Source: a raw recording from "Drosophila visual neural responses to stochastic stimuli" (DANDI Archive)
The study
The authors image neurons of the motion-detection circuit in the optic lobe of living fruit flies by two-photon microscopy during visual stimulation. They alter ion channel expression in single cell types to ask how the timing of excitatory and inhibitory inputs sets the speed tuning of the direction-selective T4 (light edges) and T5 (dark edges) cells.

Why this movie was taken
It is one of many recordings, not chosen for what it shows, so it may be uneventful. The female fly is, going by its label, a genetic control: slo RNAi transgene (slo encodes a potassium channel) with no target cell type. T4 and T5 express GCaMP6f, brighter as calcium rises (excitation 930 nm). Left panel: fluorescence at fixed contrast. Right panel: dF/F against each pixel's 25th percentile in this clip, -42.9% (black) to +452.5% (white), dim pixels damped. The clip covers 0 to 59.69 s in 195 frames, each averaging 4 raw frames (about 0.31 s; assumes 13 Hz), from the first 780 of 12762. What was shown to the fly and when is not stored. Frames appear already motion-corrected, which can leave black margins and jumps; bleaching is uncorrected. Horizontal stripes or uniform flicker are probably stray stimulus light. Smoothed by 1 px, enlarged 2x; scale not recorded, orientation uncertain.

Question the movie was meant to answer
Does T4/T5 calcium fluorescence change during the session in this control fly, and if so where, when and for how long?

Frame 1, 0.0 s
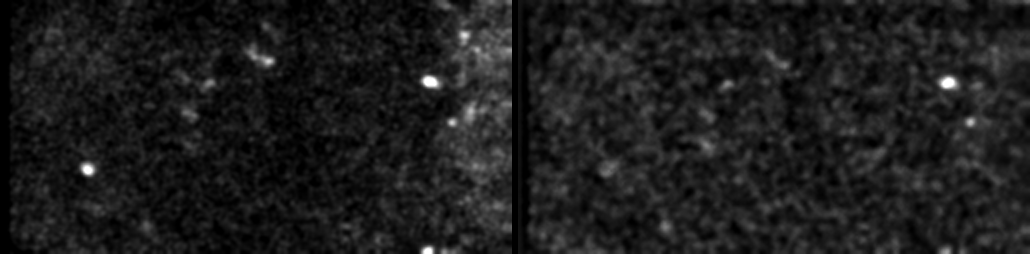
T4 and T5 are the first direction-selective neurons in the fly's motion pathway. In other work, T4 responds to brightness increments and T5 to decrements, with T4 dendrites in the medulla, T5 dendrites in the lobula, and axon terminals sorted by preferred direction into four lobula plate layers [PMC5582866]. Each cell collects excitatory and inhibitory inputs from neighbouring points in visual space. Those inputs have different time courses, so the cell depolarizes most when an edge crosses them in its preferred direction, and calcium then enters. Slo, a calcium-activated potassium channel, helps repolarize neurons, so knocking it down in an input could alter this timing. Here the RNAi has no target cell type, so the circuit should behave normally.

At the start, most of the labelled tissue is quiet: GCaMP6f is dim, with a diffuse haze at one margin that is probably neuropil. A chain of small elongated patches, perhaps neurites or terminals, is only weakly above its own baseline. One compact spot beside the haze is strongly elevated in dF/F, with a smaller one nearby. Because the baseline is taken from the dimmer part of the whole clip, this could mean high calcium now or simply sharper focus now. The equally bright spot on the far side exceeds its own baseline by much less, so resting calcium, dense indicator or autofluorescence could account for it. A single frame cannot tell whether any of this is visually driven.

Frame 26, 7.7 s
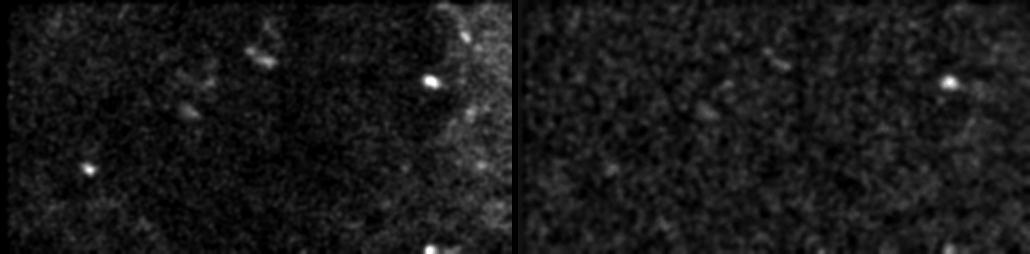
T4 and T5 show no coordinated calcium response over these eight seconds: the neuropil haze persists without a rise, and most labelled tissue stays near baseline. The compact spot beside the haze remains strongly above its baseline, dipping around 2.5 to 3.7 s and then recovering. GCaMP6f releases calcium at roughly 1 to 5 per second in other work [PMC5138832], so a single brief influx would not keep it bright this long. That leaves sustained or repeated calcium entry or, more simply, a bright structure whose focus varies.

The far spot also dims near 3.7 s and only partly recovers. Because the two spots dip at about the same time, slight tissue movement in depth is probably involved. The small neighbouring spot quickly loses its clear elevation and only flickers afterwards, and the patches in the chain fluctuate weakly without a consistent order, so none of this can be tied to a visual stimulus.

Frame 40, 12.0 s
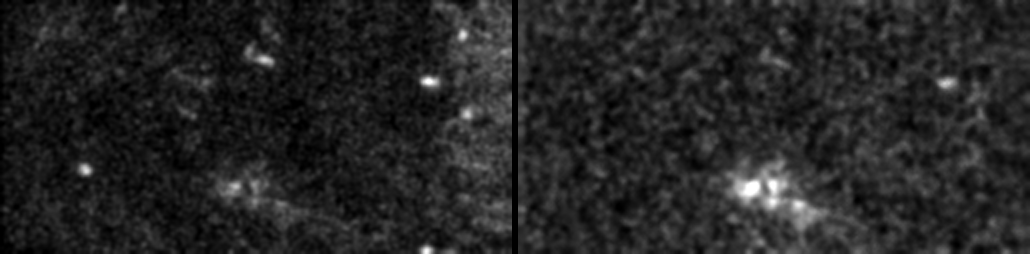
Calcium now rises sharply in previously quiet T4/T5 processes, and it moves through the tissue. One patch is lit at 11.4 s at the cropped edge on the side away from the chain. By 11.7 s an elongated strip runs inward from there, and by 12.0 s a separate cluster farther in, on the side toward the far spot, is strongly elevated while the first patch has faded. The cluster's beaded hot spots and thin trailing process suggest dendritic branches or axon terminals of one or a few cells, filled by calcium entry after depolarization.

The landmark spots barely move, so a sideways tissue shift cannot explain the advance. Loss of the first patch within about 0.6 s fits a brief calcium transient. From about 9 s the background also climbs over the whole field, dark tissue included, which is probably stray light from a brightening stimulus rather than calcium. Since neighbouring columns represent neighbouring points in visual space, a bright edge crossing successive receptive fields would explain both changes, and T4 would then be the cell type most likely driven. This is still an inference, because the stimulus is not recorded.

The haze rises only as much as the background does, so the activation is local.

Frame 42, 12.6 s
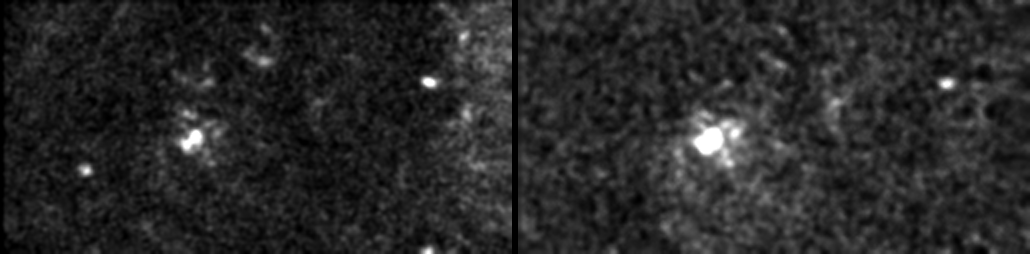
T4/T5 calcium activity shifts in order from one set of processes to the next. The cluster active at 12.0 s dims, an oblique strip running from it toward the chain of patches lights at 12.3 s, and by 12.6 s a compact site near the strip's far end is the strongest signal so far, with the old cluster almost back to baseline. Each site fading within about 0.6 s suggests short calcium entry followed by quick clearance.

Activity has now travelled steadily inward from the cropped edge for over a second, as when an edge sweeps across visual space and neighbouring columns are driven in turn. The background, probably stray stimulus light, is still climbing, so a brightening edge and therefore T4 are the likelier source. Because each frame averages about 0.3 s, the strip could be either a lit neurite or several sites firing in turn.

A faint, diffuse rise also appears at 12.3 to 12.6 s partway toward the haze. It is separate from the main path, so spread within a single cell is unlikely to explain everything. The haze itself shows no clear response.

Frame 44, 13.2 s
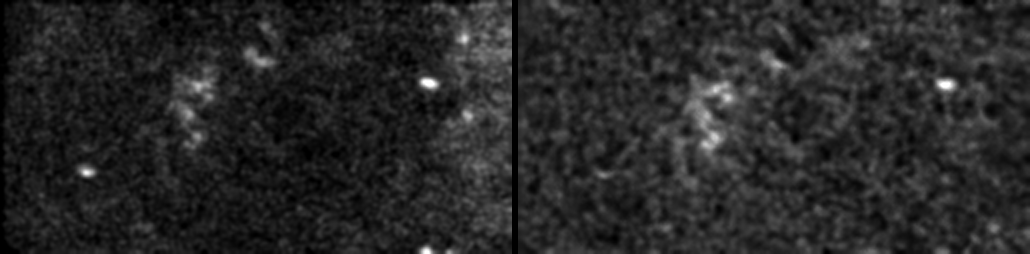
The T4/T5 calcium burst is now subsiding, while weaker activity continues along the chain of patches. The compact site that peaked around 12.6 s is still at the top of the dF/F range at 12.9 s, though smaller and resolved into two hot spots, and is only modestly elevated by 13.2 s. Such a fast fall suggests calcium entry stopped soon after the peak and the cells cleared it quickly.

As that site falls, the adjoining patch brightens at 12.9 s and the next one along is clearest at 13.2 s, continuing the earlier order. A thin process back toward the far spot also lights at 12.9 s and fades by 13.2 s; it may be a connecting neurite or another cell.

The diffuse activity nearer the haze advances too. It fades where it stood at 12.6 s, and by 13.2 s a weak rise lies farther along in the same direction, beyond the end of the chain. Two tracks moving side by side favour one edge crossing neighbouring receptive fields over spread through one cell, although no stimulus record confirms it. The haze shows no clear response.

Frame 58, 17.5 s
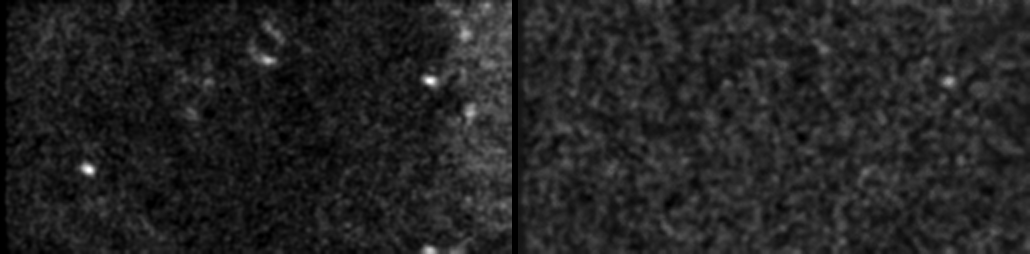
The T4/T5 burst is over, and the circuit has returned to rest. The patches along the chain that were lit at 13.2 s have nearly all faded by 13.8 s and are at baseline by 14.8 s, so calcium entry stopped and the cells cleared it within about a second. From the first lit patch at 11.4 s, the whole episode lasted roughly 2.5 s, and these processes then stay quiet through 17.5 s.

The field-wide background stays raised after the burst. If it is stray stimulus light, the scene has remained bright while the cells fell silent, as expected of neurons driven by the moving edge and not by the light level. A single passing edge with no repeat would fit.

The elongated patch nearest the haze looks brighter at 13.5 s, but the tissue slips sideways then, and its weak flicker until 16.9 s is too faint to call a response. The spot beside the haze declines slowly from about 14 s and is only slightly elevated by 17.5 s. Because it stayed high before, during and just after the burst, this is probably gradual focus drift. The haze shows no response of its own.

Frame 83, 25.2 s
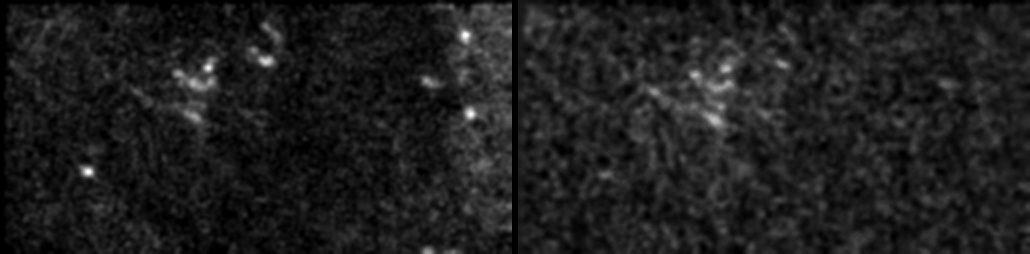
T4/T5 processes are active again after about nine quiet seconds, and the activity follows the first burst's route. Calcium rises at 23.4 s at the same cropped edge where that burst began and is strong there by 23.7 s. It passes into a diffuse region farther in at 24.0 s and a compact hot spot at 24.3 s. By 25.2 s those sites are near baseline, and several chain patches plus a thin oblique process beside them are elevated instead. A straight neurite on the far spot's side also lights at 24.6 s, and weaker diffuse activity moves along the haze side in parallel.

The same order in the same direction, 12.0 s after the first onset, makes a repeated edge sweep likelier than spontaneous firing. The background differs: it has been falling since about 21 s, with a pause near 23 to 24.6 s, whereas it climbed during the first burst. If it is stray stimulus light, a dark edge is now following the bright one, and T5 is the likelier responder.

The spot beside the haze dims and elongates as two spots within the haze sharpen, probably from slow focus drift. Drift alone would not produce an ordered advance lasting under two seconds.

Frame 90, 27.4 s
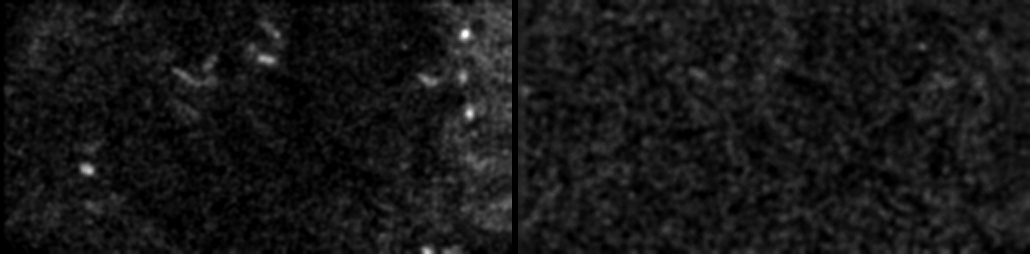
The second T4/T5 burst reaches the chain of patches and then ends. At 25.5 s calcium is highest in three closely spaced hot spots there, while the adjoining patch toward the haze rises more weakly. The oblique process lit at 25.2 s has already faded. Signal drops steeply by 25.8 s, leaves a weak residue through 26.5 to 26.8 s and is near baseline by 27.1 s. Calcium entry therefore probably stopped soon after the peak, with the tail reflecting remaining clearance and GCaMP6f's own decay.

The patches stay faintly visible in raw fluorescence after dF/F falls, so the structures are still in focus and the loss is mostly calcium, not movement. From 23.4 s the clear episode lasted 2.5 to 3 s, close to the first burst, and it also ended at the chain. The chain responds more strongly than before, while the compact site that dominated the first burst rises only slightly, so partly different cells were probably recruited along one route. The background keeps falling to its low level by about 27 s, in keeping with a dark edge that has finished crossing the view. The haze shows no clear response.

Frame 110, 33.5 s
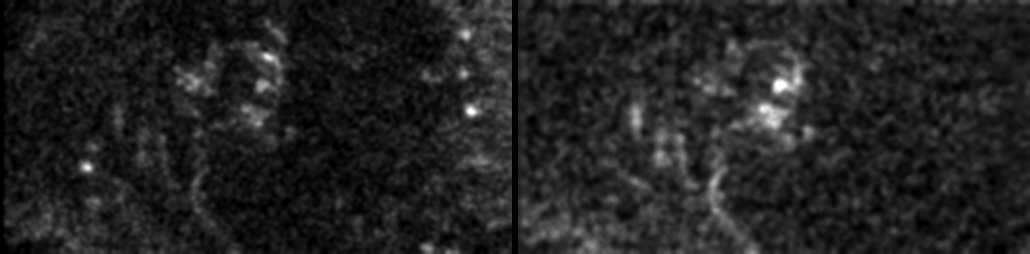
After about six quiet seconds, T4/T5 processes show a broad rise that starts at the chain, where the first two bursts ended. They are near baseline through 32.9 s. At 33.2 s one compact site at the chain's end nearest the haze is strongly elevated. By 33.5 s two sites there are lit, along with weaker chain patches, a row of short, roughly parallel processes toward the far spot, and a long curved neurite running to the opposite cropped edge. Several cells therefore depolarized within about half a second. The curved neurite is probably an axon or connecting fibre, and the parallel strips may be neighbouring columnar neurites.

The field-wide background, low since about 27 s, begins a steep climb at 33.2 s, so a bright edge entering the view could be driving T4. Part of that climb may be out-of-plane calcium glow. The haze does not dim beyond its ordinary fluctuation and sideways motion is small, so tissue movement explains this poorly, though a slight depth change cannot be excluded.

This onset comes 9.8 s after the second, shorter than the 12.0 s before it. A sweep entering from the other side would reach these cells sooner.

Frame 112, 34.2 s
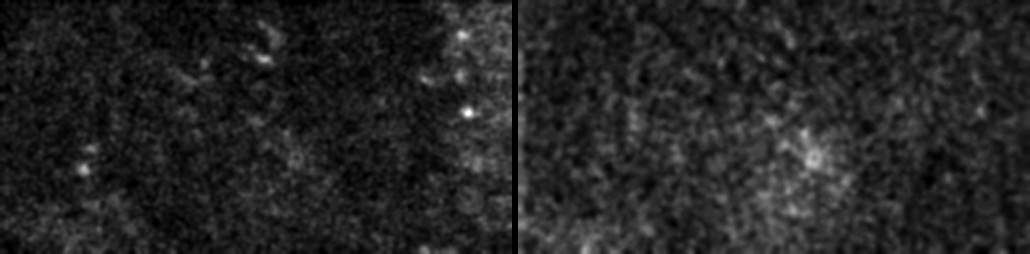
The third T4/T5 burst moves away from the chain, the reverse of the first two. By 33.8 s the strongest chain site of 33.5 s has nearly gone, while a group of three hot spots just beyond it has become intense. The parallel processes have mostly faded and the curved neurite has blurred. By 34.2 s these too are near baseline, and a diffuse glow stands still farther along, on the way to the cropped edge where the earlier bursts began.

Each site loses most of its signal within about 0.3 to 0.6 s as the next one rises. Tissue shifting in depth would not produce such an ordered advance while the haze and chain keep their layout, so successive depolarization of neighbouring cells is the better reading. The background is still climbing, so this may be a second bright edge, now travelling the opposite way across visual space and driving T4 cells with another preferred direction.

The glow is probably active processes lying just outside the focal plane. A small ring-like spot within it appears in this frame only and is no clearer than chance speckle in other diffuse regions, so it cannot be taken for a cell body.

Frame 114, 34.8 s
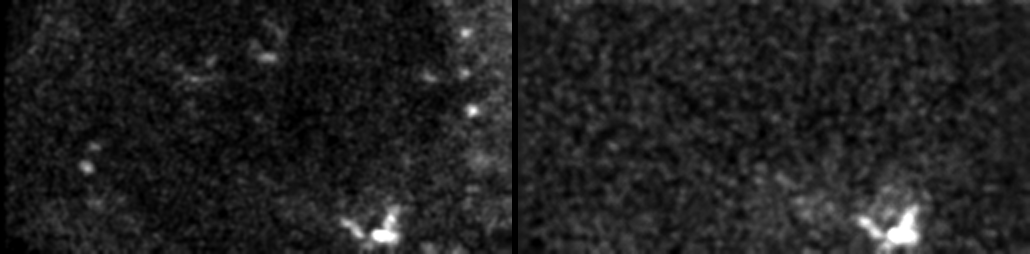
A strong T4/T5 calcium rise now appears at the cropped edge opposite the chain, where a branched structure becomes the brightest signal of this burst. One of its arms was already faintly lit at 34.5 s, so the same process probably brightened within about 0.3 s, as expected if depolarization drove calcium entry. Its forked shape suggests a dendritic or terminal arbor of one or a few cells, continuing beyond the edge.

The diffuse rise moves toward that edge by 34.5 s and has nearly gone by 34.8 s, while the chain patches, haze spots and far spot keep nearly the same layout and focus. Activity has thus passed from the chain through the diffuse region to this arbor in about 1.5 s. It ends near the place where the first two bursts began, as expected if an edge has crossed the same receptive fields in the opposite direction. The arbor's peak is far larger than anything at this edge in those bursts, which fits cells that prefer the present direction. Slow focus drift between bursts could also have changed which processes are in the plane.

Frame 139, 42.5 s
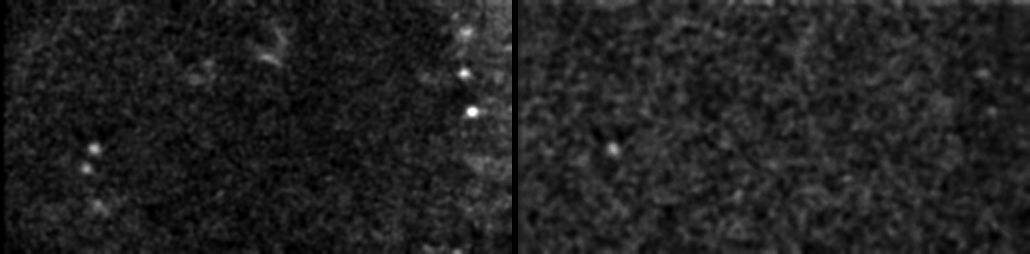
The third T4/T5 burst is over, and the labelled cells have returned to rest. The branched arbor at the cropped edge has lost most of its signal by 35.1 to 35.4 s and is at baseline by 35.7 s. Calcium entry therefore stopped soon after 34.8 s and the cells cleared it within about a second, fast but plausible for GCaMP6f. The chain patches and haze spots keep their layout across this loss, favouring a calcium transient over tissue movement.

No new burst follows through 42.5 s, although the background settles at a high level from about 38 s. If the scene is bright and still, this again shows that steady light does not drive these cells. A faint diffuse rise between the far spot and the chain at 37.2 s is gone by 38.8 s, too weak to call a response.

At the far spot, the main point slowly dims while its neighbour sharpens, becoming the only clear dF/F signal. With a haze spot also sharpening, slow focus drift is more likely than calcium entry.

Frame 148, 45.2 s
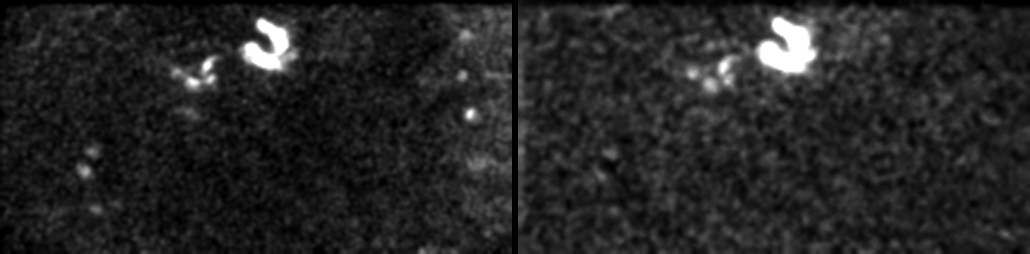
A fourth T4/T5 burst begins, with the largest local calcium rise so far. The labelled cells stay near rest through 44.6 s. At 44.9 s a hook-shaped process, already faintly visible at rest as the chain's end nearest the haze, brightens along its whole length as a beaded outline. By 45.2 s it exceeds the top of the dF/F range, and the neighbouring cluster on the side toward the far spot has also lit, more weakly.

Because both structures light up in the shapes they had at rest, calcium entry explains this better than new tissue entering focus. Two haze spots do dim slightly, so a small depth shift may contribute. The hook is probably a dendritic or terminal arbor of one or a few cells. Its roughly 0.3 s lead over the cluster fits an edge reaching adjacent receptive fields in turn, but a weaker cluster response could simply become detectable later.

The burst starts at the chain, like the third and unlike the first two, and 11.7 s after the third. With earlier gaps of 12.0 and 9.8 s, a regular stimulus is plausible if sweeps can enter from either side. The haze shows no rise.

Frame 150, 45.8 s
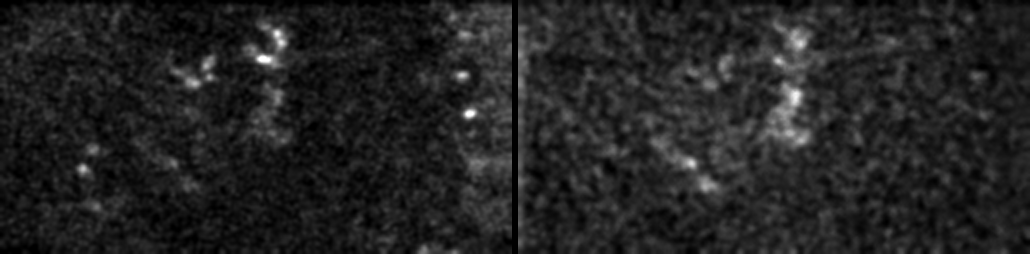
The fourth T4/T5 burst passes from the hook to neighbouring processes. At 45.5 s the hook is already falling, unevenly along its length, while the cluster beside it is still rising. These opposite changes support a real delay in the cluster's calcium response, making my earlier caveat about late detection less likely.

By 45.8 s both are only weakly elevated yet keep their shapes in raw fluorescence, so calcium clearance explains the loss better than a focus change. Meanwhile a diffuse patch lights deeper in from the hook, led by a small spot at its near end at 45.5 s, along with a beaded oblique process farther toward the far spot. Both are much weaker than the hook's peak.

Activity has thus moved away from the cropped edge at two places, as expected if an edge crosses adjacent receptive fields, although separate branches of the same cells or spontaneous firing could also contribute. Haze spots sharpen slightly, so a small depth shift may contribute, but the haze shows no broad rise.

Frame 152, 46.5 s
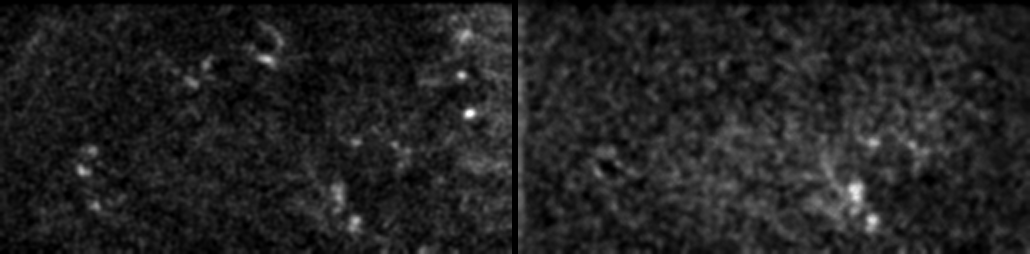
The fourth T4/T5 burst moves deeper into the tissue, still travelling away from the hook and so opposite to the first two bursts. By 46.2 s the diffuse patch has faded to a weak glow, while the oblique process stays lit along its length. By 46.5 s both are near baseline, and two compact hot spots have risen beyond the patch, on its far side from the hook. A faint thin process leads toward them, so they may be terminals or dendritic swellings of one cell. Weaker small sites also light nearer the haze.

Hook, patch and hot spots thus light in order over about 1.3 s, each losing most of its signal as the next rises, along the route the third burst took. This directed sequence fits an edge crossing successive receptive fields better than scattered spontaneous firing, though no stimulus record confirms it. The hook and haze spots keep their positions, so a sideways shift cannot explain it; a small depth change could still contribute. A faint broad glow around the new sites is probably out-of-plane activity.

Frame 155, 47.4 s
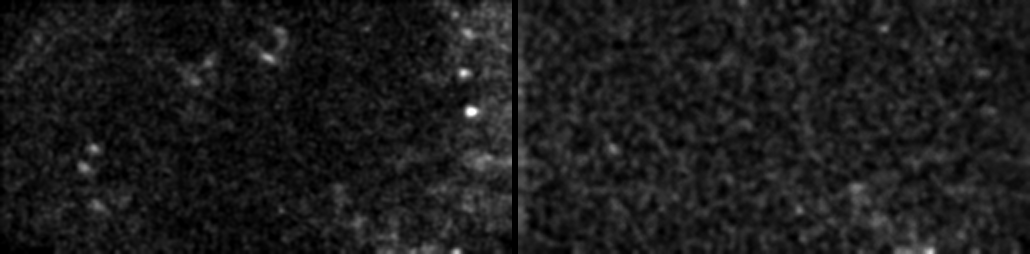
The fourth T4/T5 burst crosses to the opposite cropped edge and then ends. At 46.8 s the two hot spots exceed the top of the dF/F range, so their calcium peak comes about 1.6 s after the hook's. By 47.1 s they have lost roughly 70% of that rise and by 47.4 s little remains, implying that calcium entry stopped soon after the peak. A site beyond them lights at 47.1 s, and at 47.4 s signal remains mainly at the cropped edge itself, close to the arbor where the third burst finished.

The weaker activity nearer the haze also advances away from the hook: the small sites of 46.5 s fade as two others light deeper at 46.8 s. Parallel advance in separate processes favours an edge crossing adjacent receptive fields over spread within one cell. The field-wide background starts to fall at this point, whereas it climbed in the third burst, so this may be a dark edge on the same course, with T5 the likelier responder.

The hook and haze spots hold their layout, so calcium clearance explains the loss best, although small depth movement may speed it. The haze shows no broad rise.

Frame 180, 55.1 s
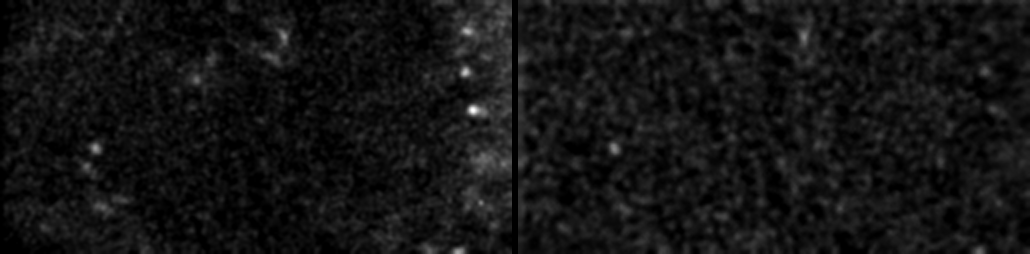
The T4/T5 circuit is back at rest after the fourth burst. The last activity, at and near the cropped edge opposite the hook, has gone by 48.6 s, so the cells have cleared their calcium, and no new wave is seen through 55.1 s. The background meanwhile falls to its low level by about 52 s and stays there. If it is stray stimulus light, the cells are as silent in a steadily dark scene as they were in a steadily bright one, and only the passing change excites them.

The hook alone shows a modest slow change. Its signal rises by 49.8 s, is clearest at 51.1 s and then shrinks to one arm, still slightly elevated at 55.1 s. That is far weaker and slower than its 45.2 s transient. The far spot's neighbour and a patch beside it also strengthen at 51.1 s, while the upper haze spots dim and later recover. Opposite changes in separate structures point to a small depth shift more than calcium entry, though slight calcium activity in the hook remains possible.

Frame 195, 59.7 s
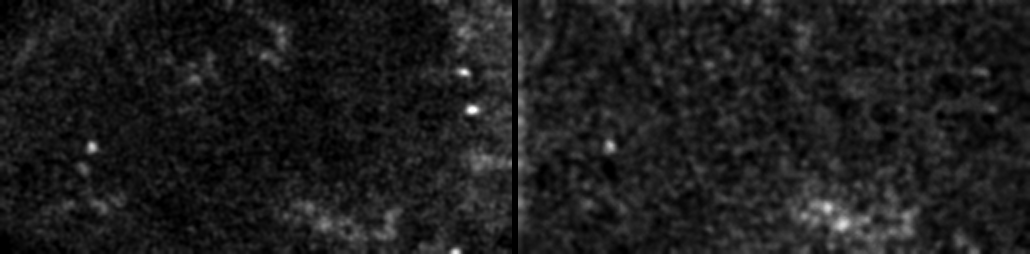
A fifth T4/T5 burst begins just as the clip ends. The labelled cells stay near rest through 59.1 s, with only weak fluctuation in the hook. At 59.4 s a patch lights at the cropped edge opposite the hook, and by 59.7 s the signal has moved inward as a band of processes with two hot spots inside a diffuse glow and a weaker patch toward the haze. Several neighbouring cells probably depolarized within about 0.6 s and took in calcium.

The start and inward movement match the first two bursts, and the background has been climbing since about 56.5 s as it did in the first. This looks like the first sweep repeating, probably a bright edge driving T4, 48.0 s after its first onset. The gap since the fourth burst is 14.5 s, longer than the others, as expected if the sweep now enters from the other side. Activity at this cropped edge has recurred every 11 to 12.5 s throughout, whichever way it was travelling.

The far spot shifts only slightly, so movement would not readily explain so strong a local rise. The decay falls outside the clip, and two frames give only the start of the path.

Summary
T4 and T5 combine excitatory and inhibitory inputs from neighbouring points in visual space, so an edge moving in the preferred direction depolarizes them and raises the calcium that GCaMP6f reports. Here the cells were mostly at rest, broken by brief bursts that travelled along one route. The first (11.4 to about 14 s) and second (23.4 to about 26 s) ran from one cropped edge to the chain of patches. The third (33.2 to about 35.5 s) and fourth (44.9 to about 48 s) ran the other way, from the chain and its hook to that edge. A fifth began at 59.4 s and started like the first. Background over the whole field rose around bursts 1, 3 and 5 and fell around 2 and 4, and stayed steady between them. That is probably stray stimulus light, so the bursts look like alternating bright and dark edges, first in one direction and then the other. Single sites faded within about a second, so calcium entry was short. Persistent bright spots changed slowly, probably through focus drift.

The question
Yes. T4/T5 fluorescence changes in four bursts of roughly 2 to 3 s, starting at 11.4, 23.4, 33.2 and 44.9 s, plus a fifth starting at 59.4 s and cut off by the end. The sites are the chain with its hook, processes beside it, weaker tracks nearer the haze, and the cropped edge opposite the hook; the haze shows no response beyond the background. The sequences at 11.4 to 13.2 s and 44.9 to 47.4 s are the best evidence, because sites rise and fall in order while landmarks hold still. Visual drive is very likely though not proven: in three other control flies the background follows nearly the same time course, bursts fall in most of the same windows, and in two of them the travel direction also reverses between the first and third. Stimulus times are still missing, and one control cannot show an effect of slo knockdown.

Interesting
1. The route reverses after the second burst. Onset gaps are uneven (12.0, 9.8, 11.7 and 14.5 s), yet activity at the cropped edge recurs every 11 to 12.5 s, as if sweeps were regular but entered from alternate sides. I am confident of the order and fairly confident that moving edges are the cause. Stimulus timestamps, or the same plane imaged in darkness, would settle it.

2. Individual sites respond unequally to the two directions. The compact site at 12.6 s is strong only in the first burst, while the arbor at the cropped edge is strong in the third and fourth and weak in the first two. This could be direction selectivity, with T4 answering the brightening sweeps and T5 the darkening ones, but slow focus drift also changes which processes are in view. My confidence is moderate. Repeated sweeps of each edge type in random order would separate these.

3. The cells are silent in both steady background states, and calcium falls quickly after each sweep: the two hot spots lose about 70% of their rise within 0.3 s after 46.8 s. Strong repolarization or inhibition could end calcium entry, though small depth movement could speed the apparent loss. I am moderately sure calcium clearance dominates. Faster imaging with a calcium-insensitive red marker would test this, and matched slo knockdown in T4/T5 would test the channel's role.

